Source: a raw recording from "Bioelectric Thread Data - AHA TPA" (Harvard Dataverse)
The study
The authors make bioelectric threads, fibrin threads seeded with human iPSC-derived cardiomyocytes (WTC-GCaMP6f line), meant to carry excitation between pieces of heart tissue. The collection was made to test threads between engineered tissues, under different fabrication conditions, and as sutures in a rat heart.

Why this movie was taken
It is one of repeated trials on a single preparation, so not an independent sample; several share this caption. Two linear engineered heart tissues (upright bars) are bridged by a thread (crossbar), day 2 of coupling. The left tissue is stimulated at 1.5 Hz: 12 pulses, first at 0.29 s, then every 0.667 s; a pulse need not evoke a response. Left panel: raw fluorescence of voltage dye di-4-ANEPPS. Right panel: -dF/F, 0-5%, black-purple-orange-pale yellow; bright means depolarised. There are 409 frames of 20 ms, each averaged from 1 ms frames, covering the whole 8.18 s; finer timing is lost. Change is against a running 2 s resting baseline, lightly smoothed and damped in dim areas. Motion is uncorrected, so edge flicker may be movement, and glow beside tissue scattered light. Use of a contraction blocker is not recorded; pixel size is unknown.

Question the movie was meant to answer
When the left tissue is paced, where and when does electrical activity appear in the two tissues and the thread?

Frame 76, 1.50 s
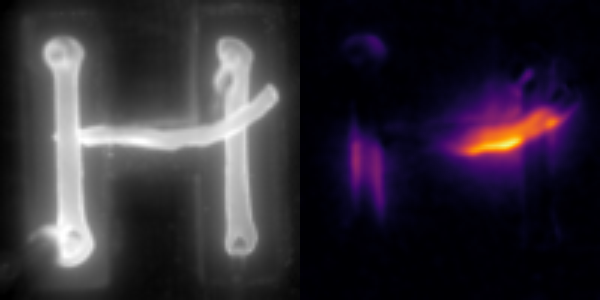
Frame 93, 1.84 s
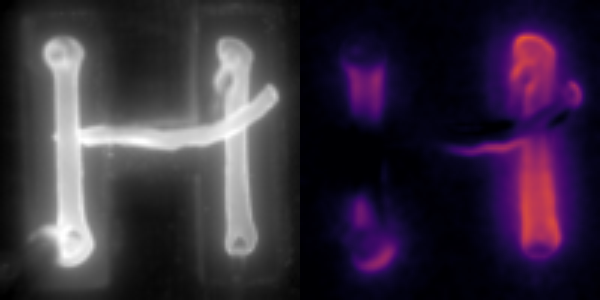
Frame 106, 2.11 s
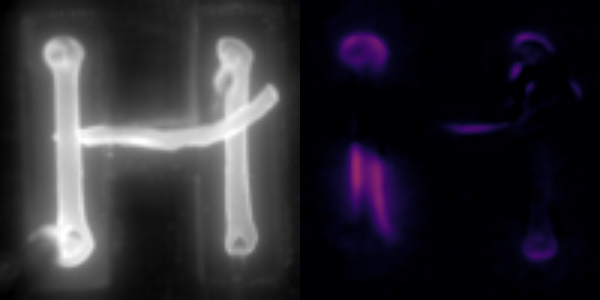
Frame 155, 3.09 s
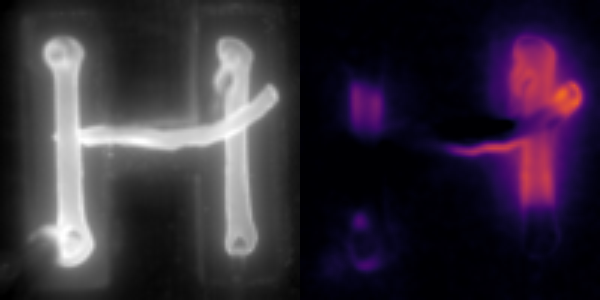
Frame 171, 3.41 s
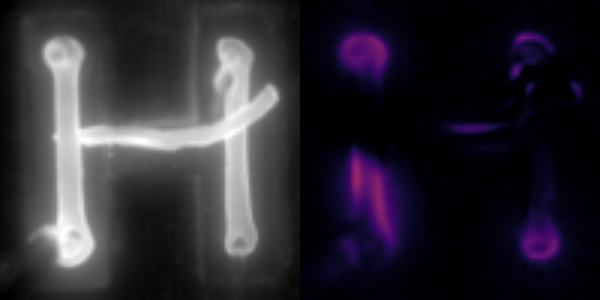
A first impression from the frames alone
Faint signal runs along the proximal thread during blocked waves: possible abortive response. Near 1.62, 3.03, 4.39, 5.59 and 7.00 s, a weak trace extends from the contact region along the recovered thread and merges with the lower-edge strip. The notes call the thread there at rest. At these moments the left wave that will fail is at the contact. If electrical, the trace would be current entering the thread without reaching threshold, which would show directly why alternate beats fail. Movement is a strong rival: the thread has just fired and is probably contracting. The trace is also not obvious when conducting waves arrive on a still thread (2.33, 7.70 s).

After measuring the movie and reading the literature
Faint thread glow is afterglow, not abortive response
The faint signal seen in the bridge thread when waves fail to cross is real, but it appears to follow the thread's own previous beat: the one time a wave failed at a rested thread it was missing, and it also appears after beats with no failing wave.

In this preparation the left tissue activates at every 0.67 s pulse but the thread follows only every second wave. The first reader saw a faint trace along the first part of the thread while the failing wave sat at the contact, and asked whether it is an abortive response: current entering the thread without firing it.

The decisive test, a contraction blocker or ratiometric recording, cannot be run here, and everything comes from one preparation. What follows rests on comparing beats.

The trace is there. It shows in the listed frames, and in the raw panel at x35-40 it is 0.19-0.37% in 12 of 12 blocked waves that follow a thread beat, against -0.09 to 0.03% in 12 of 12 waves that arrive on a rested thread and conduct. Processing of the change map therefore did not produce it.

In strict 2:1 rhythm each blocked wave also comes about 0.35 s after a thread beat, so the two causes are confounded. One event separates them. In trial 044 the last left wave arrives at 7.52 s, 1.00 s after the last thread beat, at normal size, and still fails. The trace is missing: -0.02 to 0.03%, although an injected 0.25% signal would have been recovered, and nothing shows in the frames. Conversely, in unpaced trial 035 a hump of 0.16-0.19% follows 3 of 3 tested thread beats with no left wave in progress. An earlier, cruder alignment did not show that hump.

So beyond about 8 pixels from the contact the trace is best read as a tail of the thread's own beat. In 15 of 15 beats it ends later farther along the thread. It is not a simple copy of the beat: its end slides further than activation, and the first tail in each 1.5 Hz recording is weak.

Within about 6 pixels of the contact a second signal of about 0.2% accompanies left waves whether they fail or conduct. The upper edge brightens and the lower edge goes negative, as a pull of about 0.01 pixel would give, and similar glow falls on bare dish on the other side of the tissue. Some local current spread may hide there, but it is no larger for the rested failing wave, so it does not show why alternate beats fail.

The tail's cause is untested. It has one sign across the thread at x35-40, so sideways movement alone does not explain it; axial shortening, focus, slow repolarisation or calcium-indicator crosstalk could. Cells on fibrin threads contract along them and movement artefacts with this dye are well known. The record mentions none of this, and no source paper was found.

Observation confirmed, interpretation not supported. I file it as an artefact of coincident timing.

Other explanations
1. Abortive (subthreshold) response to the failing left wave reaching mid-gap: about 6%. For: coincides with 12 of 12 post-beat blocked arrivals; all thread rows at x35-40 have the same sign. Against: absent at 1 of 1 rested blocked wave and 12 of 12 rested conducting waves; a similar tail follows 3 of 3 beats in 035 with no left wave. Not excluded: spread occurring only in a just-fired thread.
2. Sideways movement giving opposite signs on the two edges: about 10% as the whole explanation, likely for parts. For: at x28-33 upper rows brighten and row 48 goes negative on left waves (fitted shift 0.011-0.015 px); at x45-50 the lower edge is bright while the upper edge is not. Against: at x35-40 the fitted shift is about 0.0015 px and the signal is uniform across the thread. Axial shortening or focus change remains possible.
3. Scattered light from the left tissue: contributes close to the contact. Raw change (x10^-3) on the bare side is 1.45 at 2.5 px and 0.65 at 6.5 px; along the thread 1.91 at 3.5 px and 0.80 at 5.5 px. At 3.5 px the thread is brighter than the bare side, so scatter alone does not account for all. It cannot explain x35-40.
4. Real short-range current spread within about 6 px of the contact: possible, not separable from 2 and 3. Seen equally on failing and rested conducting waves, so it would not explain failure.
5. Processing artefact (running baseline, smoothing, colour map): under 5% for the three 1.5 Hz trials, as the raw panel shows the trace.

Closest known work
Nearest: PMC6224482 (passages read). Same: voltage dye di-4-ANEPPS in contracting tissue, with artefacts from uncorrected movement. Differs: whole rabbit heart, large motion.
PMC6004416 (passages read): human stem-cell cardiomyocytes on fibrin microthreads contract, increasingly along the thread, so an axial movement signal is plausible. Differs: calcium imaging, no bridged tissues, no block.
PMC10154624 (passages read): di-4-ANEPPS maps of rabbit AV node with blebbistatin show step delay and block at a junction. Same: junctional delay and block. Differs: motion suppressed, native tissue.
PMC4886689 (not opened, abstract): electrotonic conduction across scar, what the first reader's idea would resemble.
Left as new: nothing of substance; only the specific tail in this preparation.

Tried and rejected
- Integrated-profile and centroid traces: bleaching drift swamped the intensity traces; replaced by interpolated baselines.
- Raw traces aligned on thread activation against a late level only: excess positive in the five paced movies but negative in 6 of 6 beats of 035. That went against the own-beat reading. It used a single late level over a drifting record; with baselines before and after the beat, 3 of 3 tested 035 beats show a hump at 0.54-0.75 s. The three were chosen for enough quiet time on both sides.
- 051 and 053 as controls without a left wave: imperfect, because the contact tissue is depolarised just after the thread fires.
- First arrival of each 1.5 Hz recording: tail only 0.08-0.09%; close to the file start, baseline uncertain, not used as support.
- Separating left-wave lock from thread lock within the 1.5 Hz trials by beat jitter was not attempted: the delay (0.34-0.38 s) hardly varies.
- Averaging to 20 ms and 3x enlargement could blur timing and edges but cannot create a trace present after one kind of wave and absent after the other.

